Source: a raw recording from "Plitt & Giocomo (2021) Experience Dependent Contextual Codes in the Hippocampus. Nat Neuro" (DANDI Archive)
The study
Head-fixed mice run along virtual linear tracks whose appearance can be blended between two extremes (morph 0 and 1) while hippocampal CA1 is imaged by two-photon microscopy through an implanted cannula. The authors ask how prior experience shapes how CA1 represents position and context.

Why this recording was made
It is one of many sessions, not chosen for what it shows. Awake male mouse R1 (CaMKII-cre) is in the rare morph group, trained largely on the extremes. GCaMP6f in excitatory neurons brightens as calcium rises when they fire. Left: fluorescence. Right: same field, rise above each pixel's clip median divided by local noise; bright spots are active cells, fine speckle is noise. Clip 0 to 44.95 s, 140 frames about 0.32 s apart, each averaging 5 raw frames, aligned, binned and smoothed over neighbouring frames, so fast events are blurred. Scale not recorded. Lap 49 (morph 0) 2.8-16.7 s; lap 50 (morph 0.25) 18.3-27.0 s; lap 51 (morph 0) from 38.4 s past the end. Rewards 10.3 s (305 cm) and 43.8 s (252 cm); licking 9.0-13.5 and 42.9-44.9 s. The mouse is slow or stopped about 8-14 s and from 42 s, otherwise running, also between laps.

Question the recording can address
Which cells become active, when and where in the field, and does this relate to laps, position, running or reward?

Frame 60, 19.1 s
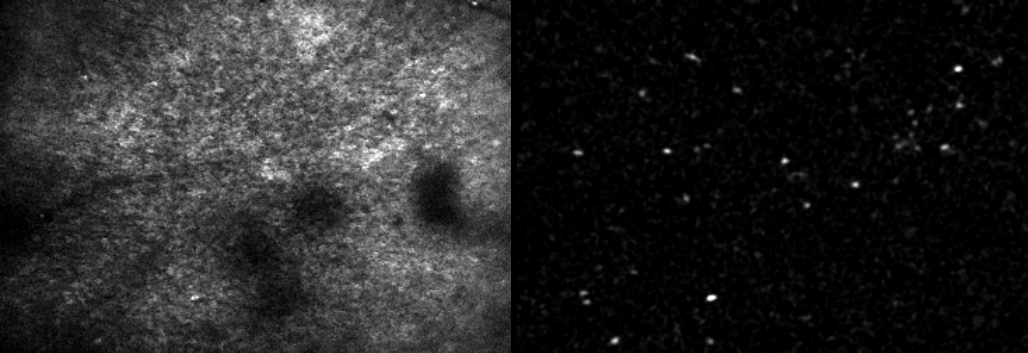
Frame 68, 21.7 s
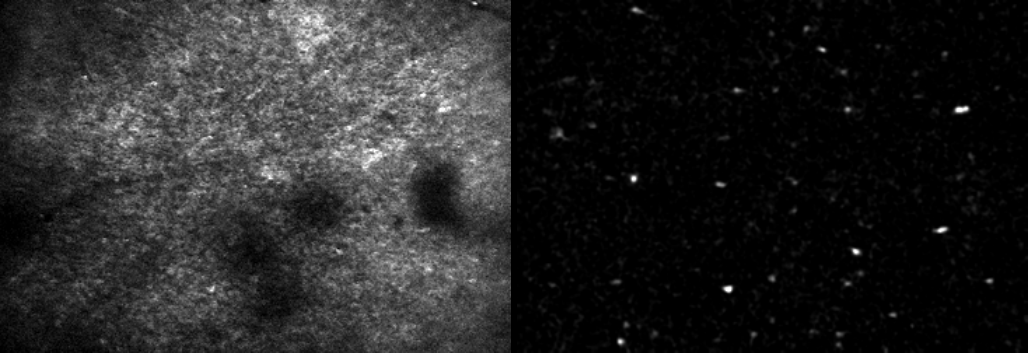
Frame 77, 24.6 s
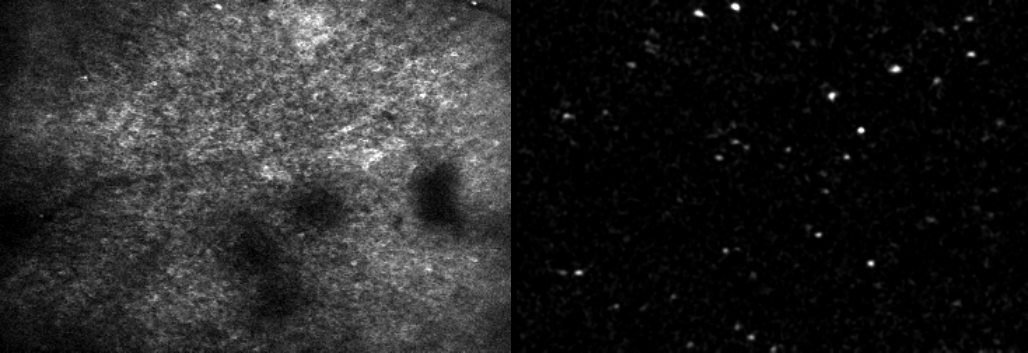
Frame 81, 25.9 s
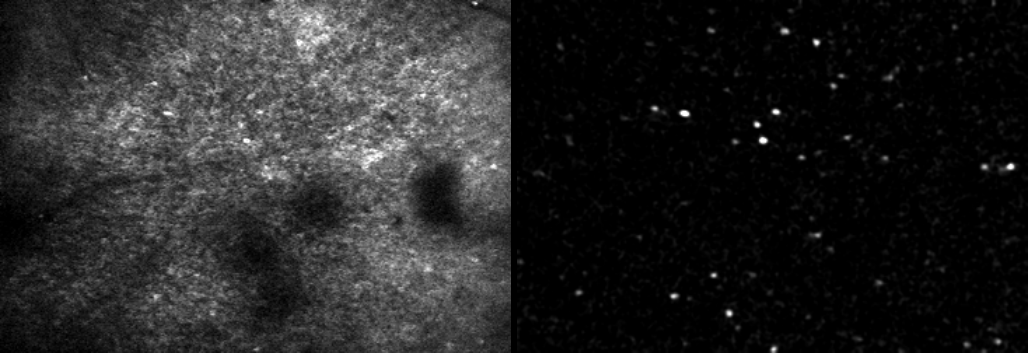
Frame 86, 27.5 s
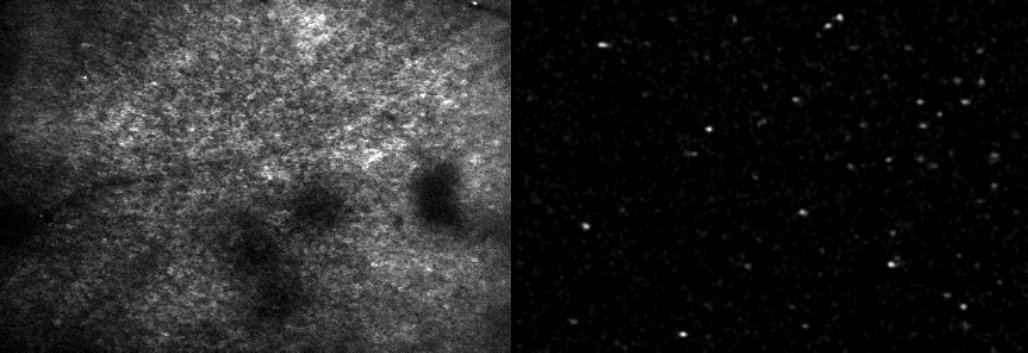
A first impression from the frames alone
A nominally small scene change (morph 0.25) replaces almost the whole active map, and the old map returns one lap later. The frames show lap 49's sequence returning in lap 51, including the pair beside the large dark patch, the cell at the lower patch's left edge and the two left-sided cells. Lap 50's sequence is made of other cells. In the notes, 23 of 35 early lap 49 cells recur near the same place in lap 51 and none in lap 50; matched-position correlation averages 0.51 versus about zero. Morph 0.25 is nominally nearer 0 than 1, so a near-complete and reversible switch is more abrupt than a graded code predicts. Because the mouse was trained largely on the extremes, an attractor-like or inferential assignment of the blend to a non-0 map is possible (inference). The return of the old map argues against drift or focus loss.

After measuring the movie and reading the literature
One blended lap swaps the active hippocampal cells
On one lap of a slightly blended virtual track, very few of the brightest nerve cells matched those seen on the laps before and after, and the earlier pattern came back on the next unblended lap; whether the blend itself caused this is untested.

The tests that would settle the cause could not be run: no other 0.25 lap and no morph 1 lap of this session is available. What follows rests on one blended lap in one mouse.

The observation holds. Laps 49 and 51, both morph 0, share their active cells: matched by position they exceed r 0.1 at 24 of 24 positions, whereas lap 50, at nominal morph 0.25, does so at 0 of 24 against either. Means are 0.469, -0.024 and -0.011, with a null of 0.00 +- 0.008. Of 64 bright spots on early lap 49, 43 return on lap 51 and 9 on lap 50, where local density alone predicts 9.2. The return is seen only for the first 250 cm.

It is not optical or a product of processing. Lap-median images correlate at about 0.98 with shifts of at most 0.05 px. The split survives other baselines, extra averaging and capping of bright spots, and no frame pairing of lap 50 with laps 49 or 51 exceeds 0.11. Activity between laps partly recurs on either side of lap 50 (after lap 49 vs after lap 50, mean 0.09, max 0.27; before lap 49 vs before lap 51, mean 0.18, max 0.36), so shared cells could be detected.

'Whole map' should be softened. Dim spots recur slightly above chance in one direction (28 of 87 vs 19.5), 5 of 26 of lap 50's brightest spots recur on lap 51 where 2.2 are expected, and lap 50 has fewer very bright spots. Near-complete is fair; complete is not shown.

The cause is inferred. Remapping prompted by the scene is simplest, and the change is as large as 0 vs 1 in this mouse's other session (0.022). Yet the mouse had no lick bout on lap 50, and disengagement can degrade place codes with mean activity unchanged (PMC9076532). Its slowing near 250-310 cm argues against this without excluding it. A second lap of the same kind would be needed even to call lap 50's activity a map. Alignment to the other session was exact, but activity barely carried over, and lap 49 matched morph 1 as well as morph 0.

Other animals give no firm contrast. Frequent-morph pairs share some activity early (0.16, 0.06) but none late (-0.10, -0.05).

The source paper could not be opened; discrete remapping in rare-morph mice is, from memory, its main result. The nearest paper I opened, PMC7282808, already treats all-or-none switching at intermediate scenes. What remains is a clear single-lap example.

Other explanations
1) Disengagement, 0.2. No lick bout or recorded reward on lap 50; PMC9076532 reports degraded place codes on disengaged laps with mean activity unchanged, so lap 50's normal active fraction does not exclude it, and its fewer very bright spots fit it. Against: slowing to 30 cm/s near 250-310 cm, where disengaged mice ran uniformly, and an isolated lap rather than a streak. Not excluded.
2) Spontaneous switch unrelated to the scene, 0.1. 1 lap cannot exclude it.
3) New or unstable pattern for an unfamiliar blend, rather than the stored morph 1 map: untested, compatible with the scene as cause.
4) Effective stimulus farther from 0 than nominal (jitter or label): untestable here.
5) Missed reward as cause: rejected, the difference starts before any reward position.
6) Drift, focus: rejected. Position offset: rejected (max 0.11). Speed: ranges overlap, but early lap 50 has 12 frames against 14 and 17; no speed-matched test is possible with one lap.

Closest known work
Nearest opened: PMC7282808, which reviews morph experiments where the hippocampus switches between no and complete remapping, and explains them by hidden-state inference. Same: a near-complete map change for an intermediate scene. Differs: theory and review, mostly rat enclosures. Left as new: only a single-lap, visible and reversed example at nominal 0.25 in VR, not a new principle.
PMC4046921 (opened): model in which orthogonal memories give abrupt, coherent transitions.
PMC9065029 (opened): CA1 imaging with geometric morphs; partly correlated maps across days.
PMC9076532 (opened): disengagement degrades place codes; main rival.
PMC8893323, PMC2680068, PMC2904215: not openable.

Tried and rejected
Naming lap 50's map from the other R1 session: no power. First recurrence count ignored cell density and printed only one threshold; replaced.
PROCESSING CHECKS: median subtraction hides cells active most of the clip, so I recomputed from the left panel with 20th-percentile and between-lap baselines: 49-51 0.372 and 0.455; 49-50 0.059 and 0.064; 50-51 0.056 and 0.067. With no baseline removed everything correlates (0.954, 0.940, 0.937) because resting tissue brightness dominates; that measure is uninformative but does show that only activity above rest differs. Extra averaging over 3-7 frames leaves the split (0.53-0.55 vs -0.03 to -0.06). Capping bright spots at 45 leaves 0.432 vs -0.013 and -0.005, so a few very bright cells do not drive it. Binning and averaging therefore cannot have produced it. Excerpting can mislead: 45 s holds 1 blended lap. Raw unaveraged frames were not available.

